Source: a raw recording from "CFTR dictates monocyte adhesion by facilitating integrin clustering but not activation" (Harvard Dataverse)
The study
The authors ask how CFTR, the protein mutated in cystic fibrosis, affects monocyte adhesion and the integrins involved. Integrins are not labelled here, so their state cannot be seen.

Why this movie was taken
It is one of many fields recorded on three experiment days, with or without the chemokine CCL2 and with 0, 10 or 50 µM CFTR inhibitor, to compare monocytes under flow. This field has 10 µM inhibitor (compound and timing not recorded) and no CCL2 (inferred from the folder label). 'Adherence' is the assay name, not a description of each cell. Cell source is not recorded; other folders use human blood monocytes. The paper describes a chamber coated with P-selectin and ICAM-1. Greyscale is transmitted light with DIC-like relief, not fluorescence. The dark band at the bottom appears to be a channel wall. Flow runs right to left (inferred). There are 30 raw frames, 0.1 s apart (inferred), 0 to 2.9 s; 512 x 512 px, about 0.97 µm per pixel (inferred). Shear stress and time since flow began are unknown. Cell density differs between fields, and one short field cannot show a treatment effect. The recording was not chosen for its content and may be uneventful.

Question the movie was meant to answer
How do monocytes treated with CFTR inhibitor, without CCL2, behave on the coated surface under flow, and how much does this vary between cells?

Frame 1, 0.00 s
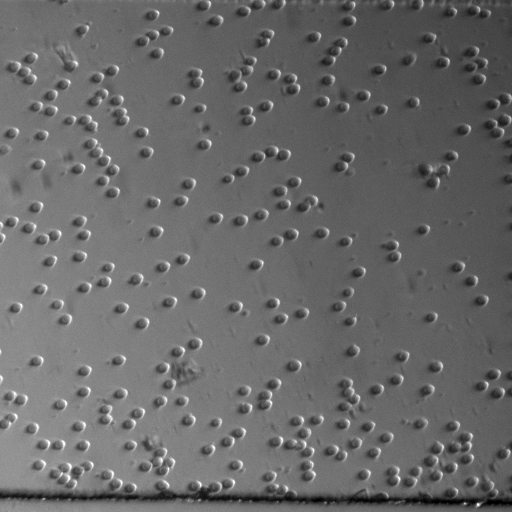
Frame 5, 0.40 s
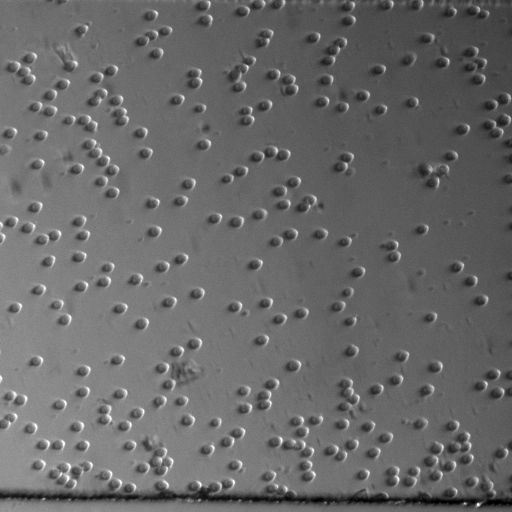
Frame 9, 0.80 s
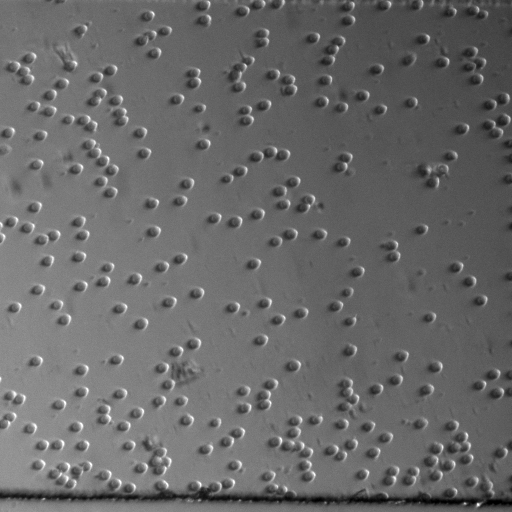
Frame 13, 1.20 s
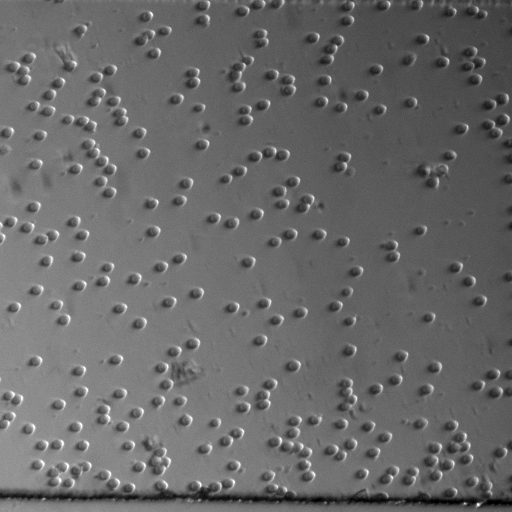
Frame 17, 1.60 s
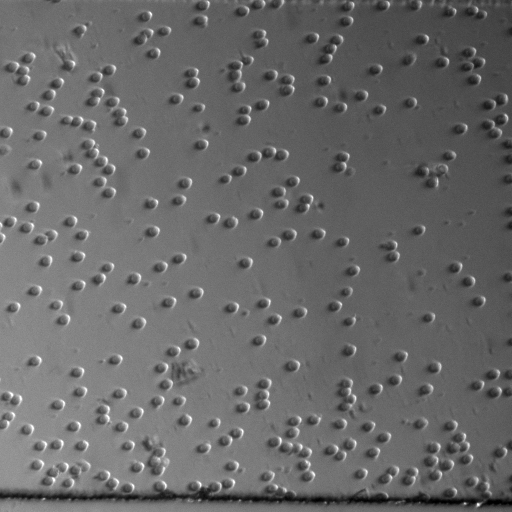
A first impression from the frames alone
One monocyte appears to swing round its nearly fixed partner at a roughly constant distance. Seen: the partner moves only about 1 µm in 2.9 s, while the other cell moves about 8 µm downstream and also several µm across the flow, toward its partner's line. By eye on the contact sheets, the centre-to-centre distance stays at roughly 13 to 15 µm, close to one cell diameter, so the path looks like an arc. A cell held only by the coating should mostly go straight downstream. Inference: the fixed cell may hold the mobile one through a cell-cell link, for example L-selectin to PSGL-1 or a membrane tether, and act as a hinge. Off-centre bonds to the coating or flow disturbed by the partner could also give a sideways path.

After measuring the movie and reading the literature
A rolling monocyte's sideways jump, not a hinge
One slowly rolling monocyte near a neighbour made a single 0.3-second jump forward and sideways and then rolled straight on, so it did not swing round the neighbour at a fixed distance; why it jumped sideways was not tested.

The tests that would settle a cell-cell link, receptor blockade and a membrane label, cannot be run on this recording. What can be tested is the geometry, in one pair, and there the hinge fails.

The reader saw a monocyte near an almost fixed neighbour and suggested that it swings round it as if hinged. The displacements read by eye are right: about 9 px downstream and 2.8 px across in 2.9 s, against about 1.4 px for the partner. The smooth arc is not there. For 1.2 s the cell creeps. Between frames 12 and 16 it makes one step, 4 px downstream and 2.6 px across. It then rolls straight on. The separation is 15.0 px, dips to 14.2, and climbs to 16.5. An arc fits worse than a straight line, and after the step it would need 2.8 px more sideways motion. A synthetic hinge was recovered to within 0.45 px, so the method would have seen one. Debris stays put and the frames are raw, so drift or averaging did not make the step.

Some measurements lean the other way. The sideways step does keep this pair closer to constant distance than a straight path would (7th and 15th percentile in two nulls). Among 28 comparable pairs in three movies, 20 moved across the flow in the direction an arc requires and 12 were unusually steady; yet only 16 were steadier than a straight pass, and just one stayed within 1 px, as a straight pass predicted. Sideways steps of 2 px or more occurred in 5 of 52 cells near a neighbour and 0 of 49 isolated cells, p = 0.057 with a cut chosen afterwards; the overall comparison gives p = 0.13 and the steps do not favour the neighbour's side. A mild influence of neighbours, by contact or disturbed flow, therefore remains open.

The best reading is a microjump of a rolling cell. Fast steps of similar size occur in 32 of 345 lone cells, in all six movies, though none with as large a cross-flow part. That a bond to the coating failed is inferred from published tether-break jumps on P-selectin. A small tag travels with the cell after the step; simulated P-selectin-bound cells with pseudopods swing across the flow with no partner. Linking tag and step is untested.

The source paper was not accessible, and the record mentions no such motion. Nothing here bears on CFTR or integrins, and nothing new is established.

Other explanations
1. Cell-cell tether acting as a hinge, about 0.06. For: motion toward the partner; 7th-15th percentile for steady separation; weak group tendency in the arc direction (20 of 28). Against: all cross-flow motion is in one step; separation shortens, then exceeds its start; the path afterwards is straight where an arc needs 2.8 px more; partner not pulled. A slack or lengthening tether cannot be excluded. The decisive tests (L-selectin or PSGL-1 blockade, membrane label) cannot be run on these data.
2. Neighbour-disturbed flow, or a brief bump, about 0.15. For: steps with cross-flow >=2 px were seen in 5 of 52 near cells and 0 of 49 isolated (Fisher p = 0.057, cut chosen after seeing the data); the 20 of 28 tendency, which cells deflecting around neighbours would also give. Against: overall near/isolated comparison p = 0.13 (p = 0.09 at >=1.5 px); steps go toward the nearest cell in only 21 of 52; crowding adds tracking error. Clearly touching pairs have centres about 8.5-10 px apart, so direct body contact at 14-15 px is unlikely.
3. Catching on the surface mark, about 0.05. The cell ends over it; one event cannot test it.
4. Drift, splice or tracking artefact, about 0.02.

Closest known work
Nearest: PMC4928115 (opened at passages): mouse neutrophils rolling on P-selectin; breaking of load-bearing tethers gives a sudden forward microjump. Same: slow phase, abrupt step, resumed rolling. Differs: labelled tethers, neutrophils, high shear; the passages read report no sideways steps.
PMC4474963 (opened at passages): simulated neutrophils with pseudopods; P-selectin/PSGL-1 bonds make the body swing perpendicular to flow without a partner. Differs: simulation, different cell.
PMC8230032 (opened at passages): review; tether detachment gives jumps of about 2 µm.
PMC13685610 (opened at passages): a follow-up to the study; rolling and tethers appear only as background in the passages read.
PMC8113856 and PMC3656870: seen in search results only.
Left as new: nothing established; one unlabelled sideways step beside a neighbour.

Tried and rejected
Correction: an earlier draft said that no comparable pair kept a tighter distance than a straight pass would. That was wrong; rechecked with the partner's motion included, 16 of 28 did (15 of 27 without the named pair), which is what chance gives (p = 0.57 and 0.70).
Arc against straight line: arc fits worse. Arc prediction after the jump fails by 2.8 px. Synthetic hinge recovered to within 0.45 px, so the method can see one.
Group null using lone-cell cross-flow motion: 12 of 28 at or below the 10th percentile (about 3 expected), 6 of 7 tighter than straight in the main movie, dy against arc prediction rho = 0.39, p = 0.04. The correlation comes from the CCL2 movie (0.59) and is near zero in the main movie (0.14) and field 4 (0.08). Pairs share cells, lone cells are a narrow null, and cells rounding one another give the same sign, so I do not read this as hinges.
Main-movie excess of steady pairs, 9 of 31 below the 10th percentile: several are touching cells passing one another; field 4 gives 1 of 25.
Cross-flow steps, 9 pair against 0 lone, fell to 5 of 52 against 0 of 49 after removing near-wall and edge tracks.
Lone-cell drift as a refutation is weak: 2 of 50 moving lone cells have net |dy| >= 2.5 px; 11 of 243 cells drift at least as far sideways as this one.

